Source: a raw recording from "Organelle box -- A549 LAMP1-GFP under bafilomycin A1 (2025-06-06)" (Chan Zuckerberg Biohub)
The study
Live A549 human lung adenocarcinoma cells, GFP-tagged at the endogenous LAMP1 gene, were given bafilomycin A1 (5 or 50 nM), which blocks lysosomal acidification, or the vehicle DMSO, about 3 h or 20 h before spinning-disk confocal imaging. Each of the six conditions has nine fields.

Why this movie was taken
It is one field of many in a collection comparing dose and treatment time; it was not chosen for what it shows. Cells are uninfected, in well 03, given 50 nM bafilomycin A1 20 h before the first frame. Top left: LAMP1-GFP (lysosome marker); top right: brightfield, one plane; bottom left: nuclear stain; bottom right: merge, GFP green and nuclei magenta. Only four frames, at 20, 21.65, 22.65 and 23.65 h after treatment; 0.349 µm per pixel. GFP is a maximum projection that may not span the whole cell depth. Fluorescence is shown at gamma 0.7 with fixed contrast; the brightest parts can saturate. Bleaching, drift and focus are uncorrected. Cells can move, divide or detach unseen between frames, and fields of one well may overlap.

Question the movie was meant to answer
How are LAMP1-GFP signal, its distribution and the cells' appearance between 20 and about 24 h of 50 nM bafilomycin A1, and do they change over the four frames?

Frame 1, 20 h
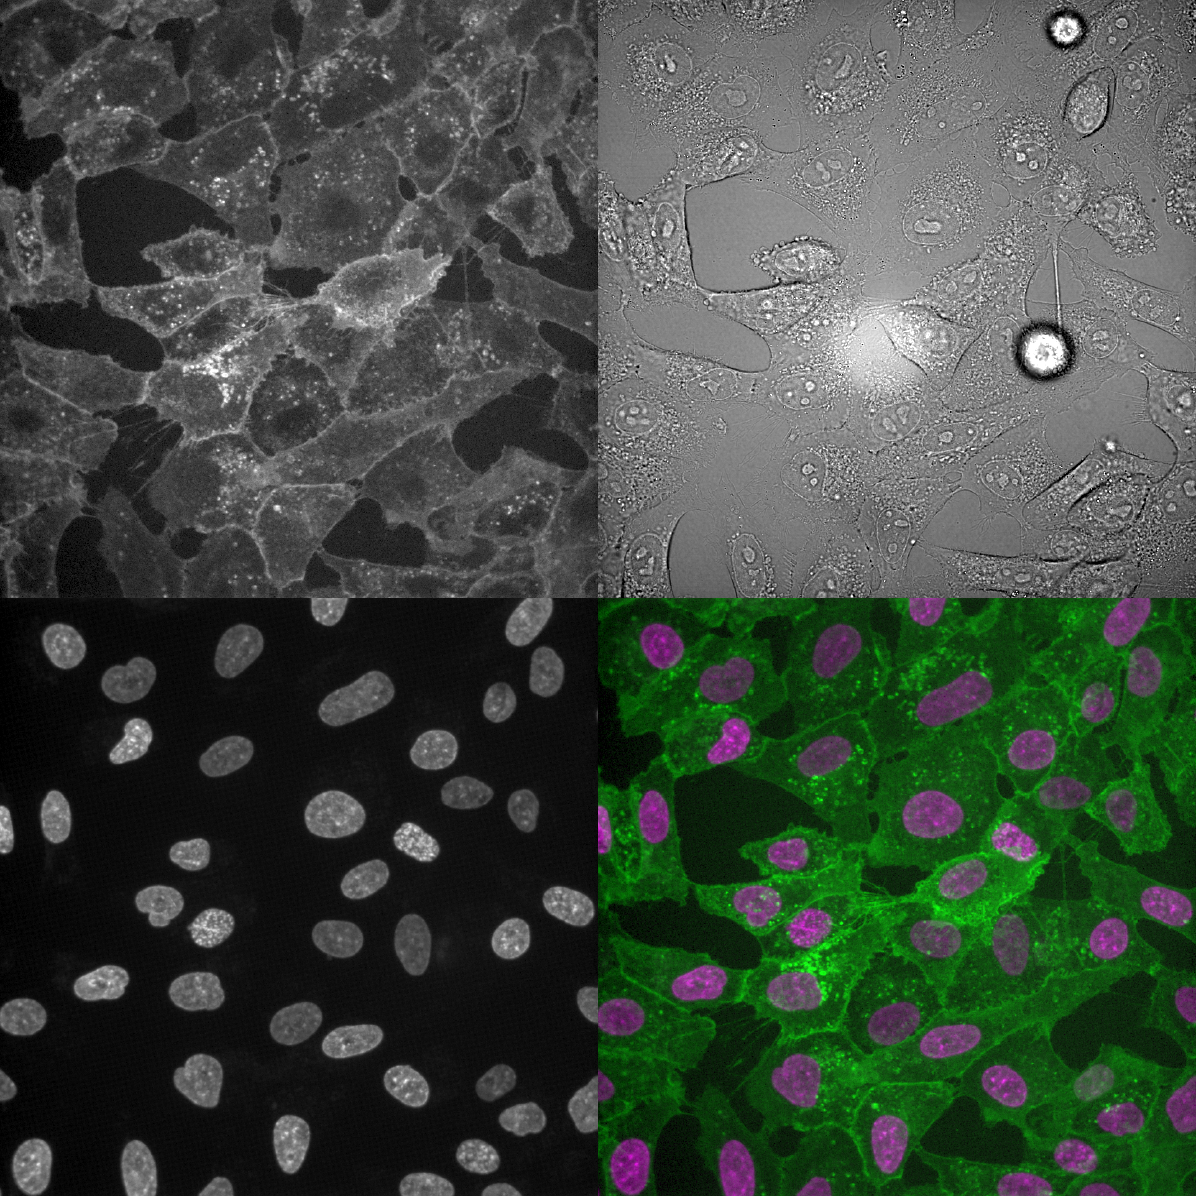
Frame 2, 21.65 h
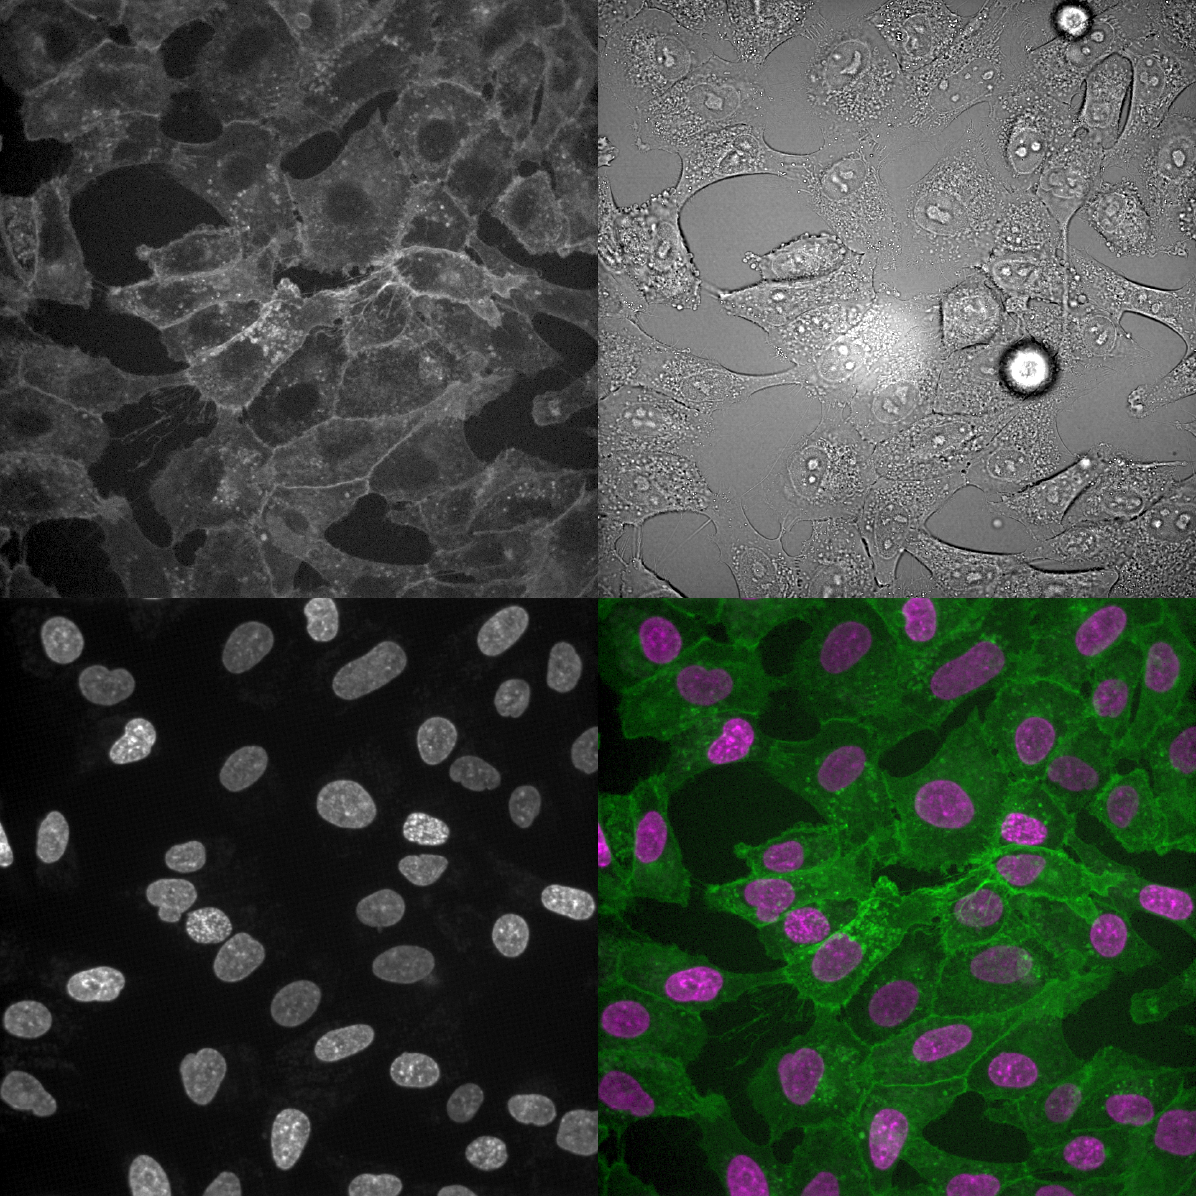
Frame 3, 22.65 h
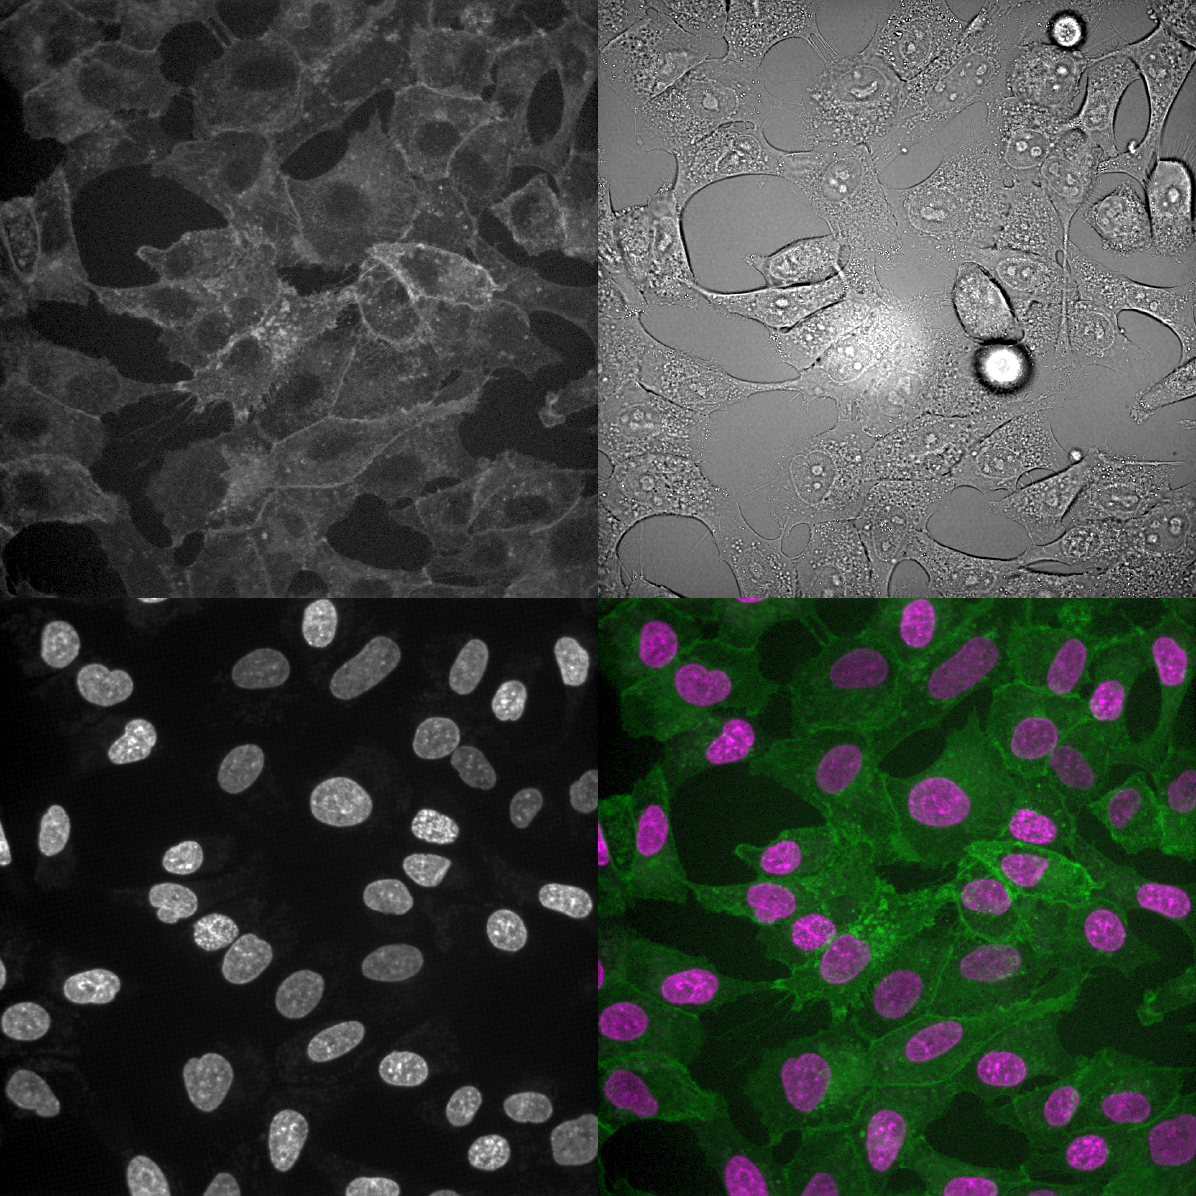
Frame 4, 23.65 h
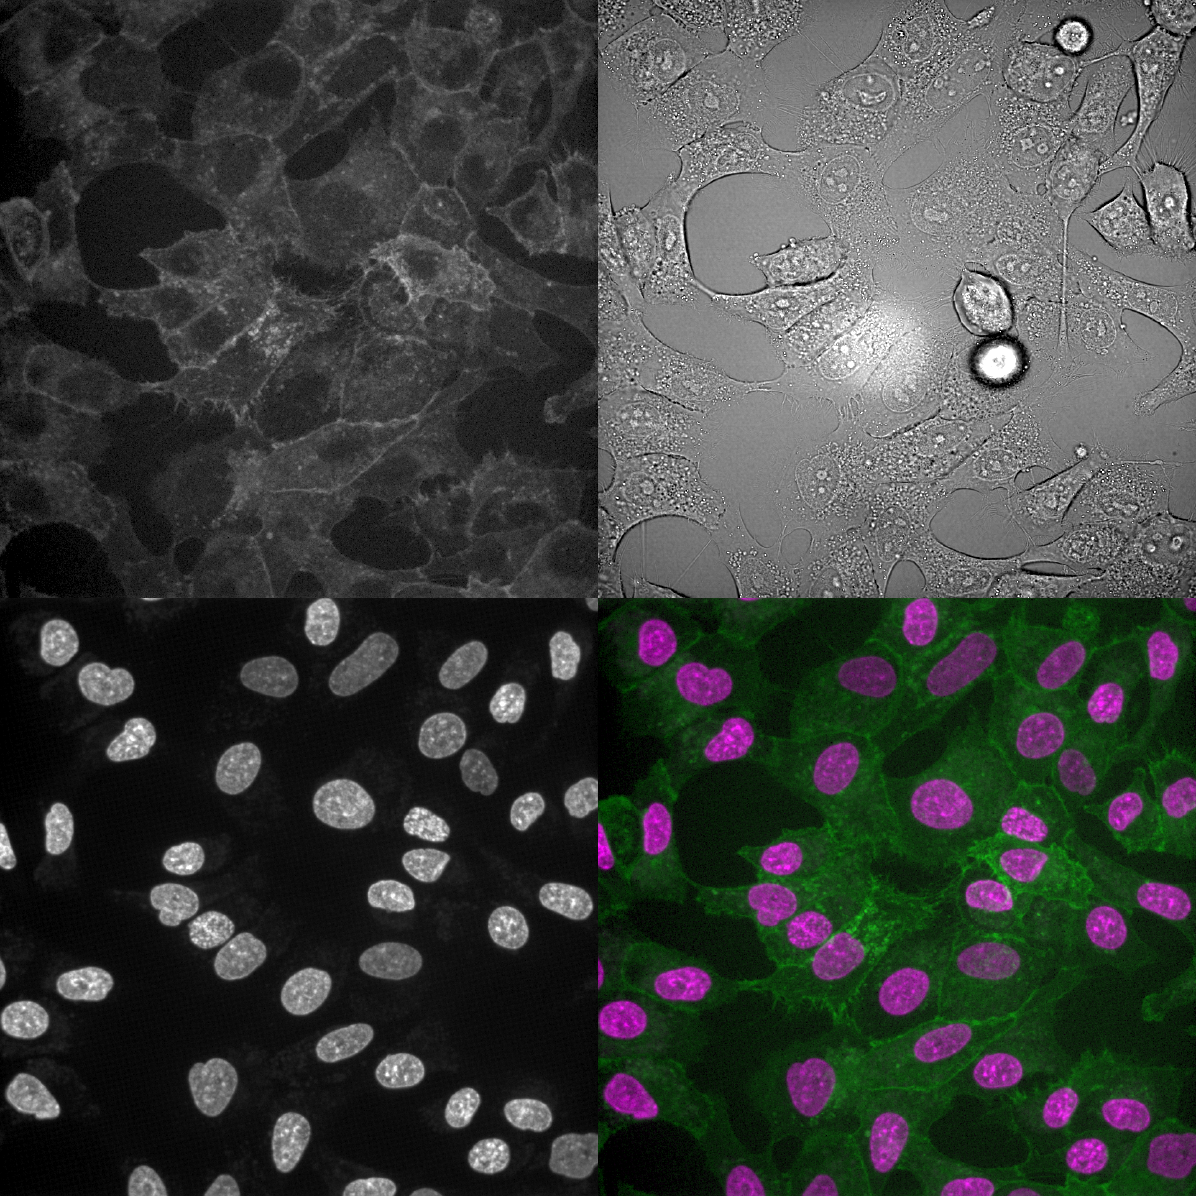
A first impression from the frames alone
LAMP1 sits mostly on borders and in haze, not in perinuclear clusters, after 20 h of V-ATPase block. Seen: outlined borders and fringes over a haze with few puncta. The notes record about 2% of signal in puncta, against 3 to 4% in two vehicle fields, and a 3 h, 50 nM field that still looks punctate. Inference: a slow shift of LAMP1 to the surface or to non-lysosomal membranes, through lysosomal exocytosis, failed delivery of endocytosed LAMP1 or altered recycling. Loss of GFP quenching in neutralised compartments is not an obvious cause, because the GFP-tagged LAMP1 tail normally faces the cytosol. Density and single-well effects remain open.

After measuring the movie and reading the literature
Lysosome marker spreads out after long acid block
About 20 hours after a drug that stops lysosomes acidifying, the lysosome marker LAMP1 no longer stood out as bright clusters against a dim cell in 54 of 58 cells at the higher dose (one well), but was mixed with a cell-wide haze, bright cell borders and scattered dots, whereas only 2 of 58 cells in three comparison wells looked so even.

Whether LAMP1 reached the cell surface could not be tested here: that needs LAMP1 antibody on unpermeabilised cells, full-depth stacks and replicate wells. What follows concerns the pattern only.

LAMP1 marks the lysosome membrane, and in A549 vehicle fields it forms compact clusters beside the nucleus. At 20 h of 50 nM bafilomycin, cell outlines, fringes and retraction fibres are bright, the cell body is hazy, and the puncta are more scattered, although some cells keep a perinuclear group.

Low contrast, meaning a brightest 1% no more than four times the cell's median, was found in 28 of 30 cells here, 26 of 28 in a second field of the same well and 15 of 20 in the 5 nM 20 h well. It was found in 0 of 22 cells at DMSO 20 h, 1 of 17 at 50 nM for 3 h and 1 of 19 at DMSO 3 h. At 50 nM the haze is two to three times higher, and border-like lines per nucleus are more numerous in all three 20 h drug fields. So two of two long-treated wells show it and none of three others, with one well per condition.

Several results narrow the claim. Putting control puncta on the main field's haze gives nearly the main field's ratio, so this contrast mostly measures haze. Peaks above the median are about a third lower, but spots per nucleus overlap with controls (34, 39 and 43 against 49, 39 and 61). A looser puncta share did not separate the second 50 nM field or 5 nM from DMSO 20 h. The 5 nM haze gain is within background error. Total signal per nucleus is not raised, so more LAMP1 is not needed, though the mask was rough.

The projection could contribute: it adds upper and lower membranes and out-of-focus light, and crowded, thicker cells would look hazier. The 50 nM field is crowded. Against this as the whole cause, the sparse 5 nM field and neighbour-matched cells keep the low ratio, though only six main cells could be matched, and blurring controls does not reproduce it. Saturation is negligible.

The best reading is a slow, drug-related shift towards surface and dispersed membranes; cause beyond the drug condition and route are untested. The frames do not show it happening, since every field dims and the 20 h vehicle cells round up.

The dataset has no paper. The nearest opened, on PC-3 cells, reports larger and more numerous LAMP1 lysosomes after V-ATPase inhibition. Return of LAMP1 to the surface after failed delivery is known for Arl8b loss. The border and haze pattern after long bafilomycin was not found in ten searches of open titles and abstracts.

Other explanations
1. Projection and cell shape. A maximum projection stacks upper and lower membranes and out-of-focus light; crowded, thicker cells would look hazier and side walls brighter. For: 50 nM 20 h cells are more crowded. Against: neighbour-matched cells and the sparse 5 nM field keep a low ratio. About 10% as sole cause; likely adds to the haze.
2. Density. For: about 40-44 nuclei against 24-30; haze rises with neighbours in four of six fields and puncta share falls with them in the main field (rho -0.44). Against: as above, but only 6 main cells could be matched. About 10% as sole cause, overlapping rival 1.
3. Well or plating effect. Two drug wells agree, but there is one well per condition. About 8%.
4. Clusters outside the sampled depth or defocus. Puncta are sharp, and blur up to 3 px does not reproduce the ratio. About 5%; stacks were not available.
5. More LAMP1 synthesis or slower loss, with overflow. For: higher near-nucleus signal. Against: total per nucleus is not raised. About 20% as a contributor.
6. Loss of GFP quenching. A tag on the usual cytosolic tail would not be quenched (established knowledge; the record does not state the terminus), and this would not outline cells. Below 5%.
7. Imaging light. It cannot explain frame 1 from within this movie, but later frames are affected: 50 nM 3 h falls from 7.58 to 4.39 over its frames while DMSO 3 h stays at 6.25 to 6.07. The first fall could be drug, light or rounding; it was not resolved.

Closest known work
Nearest opened: PMC5703614 (passages read). PC-3 cells, V-ATPase inhibitors for 24-48 h. Same: long V-ATPase block, LAMP1 imaged, vesicle traffic and recycling disturbed. Differs: LAMP1 lysosomes are reported larger and more numerous; the passages read describe no LAMP1 on borders. Left as new: the border and haze pattern in live A549 with endogenously tagged LAMP1 at 20 h, absent at 3 h.
PMC13193097 (passages read): Arl8b depletion in HeLa sends newly made, endocytosed LAMP1 back to the surface through Rab11a. Same kind of shift; different cause, and surface staining was done there.
PMC13327611 (passages read): SARS-CoV-2 virus-like infection raises surface LAMP1 and bafilomycin raises viral egress; surface LAMP1 after bafilomycin alone is not in the passages read.
PMC12563051 (passages read): bafilomycin in HeLa and A549; EGF receptor reaches LAMP1 compartments later. LAMP1 redistribution is not in the passages read.
PMC10411645 (passages read): chloroquine and bafilomycin in retinal pigment cells; no surface LAMP1 in the passages read.
PMC12864862 (abstract opening only): AREL1 loss, through V-ATPase subunits, gives more peripheral lysosomes, not diffuse LAMP1.

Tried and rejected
- My first version suggested more LAMP1 per cell; total signal per nucleus does not support that, so it was dropped.
- Ring-to-far signal and 'far' haze used an over-wide cell mask and were not relied on. The 5 nM ring-to-far value did not differ from controls.
- An automatic cell mask was unstable (cell fraction 0.60-0.91), so hand-placed cell-free boxes replaced it. A loose puncta share from that run separated the main field weakly from DMSO 20 h (AUC 0.24), not the second 50 nM field (0.48) or 5 nM (0.61).
- One script gave no output; the next had a box on a cell in the second 50 nM field and stopped with an error. Both were replaced by a check.
- Change over the four frames was not used: every field dims and the DMSO 20 h cells round up.
- No valid separate measure of perinuclear position was obtained.
- Side note: the DMSO 20 h field was largely rounded by frame 4 while the 20 h drug fields viewed stayed spread; DMSO 3 h mostly stayed spread, so drug protection is not established.

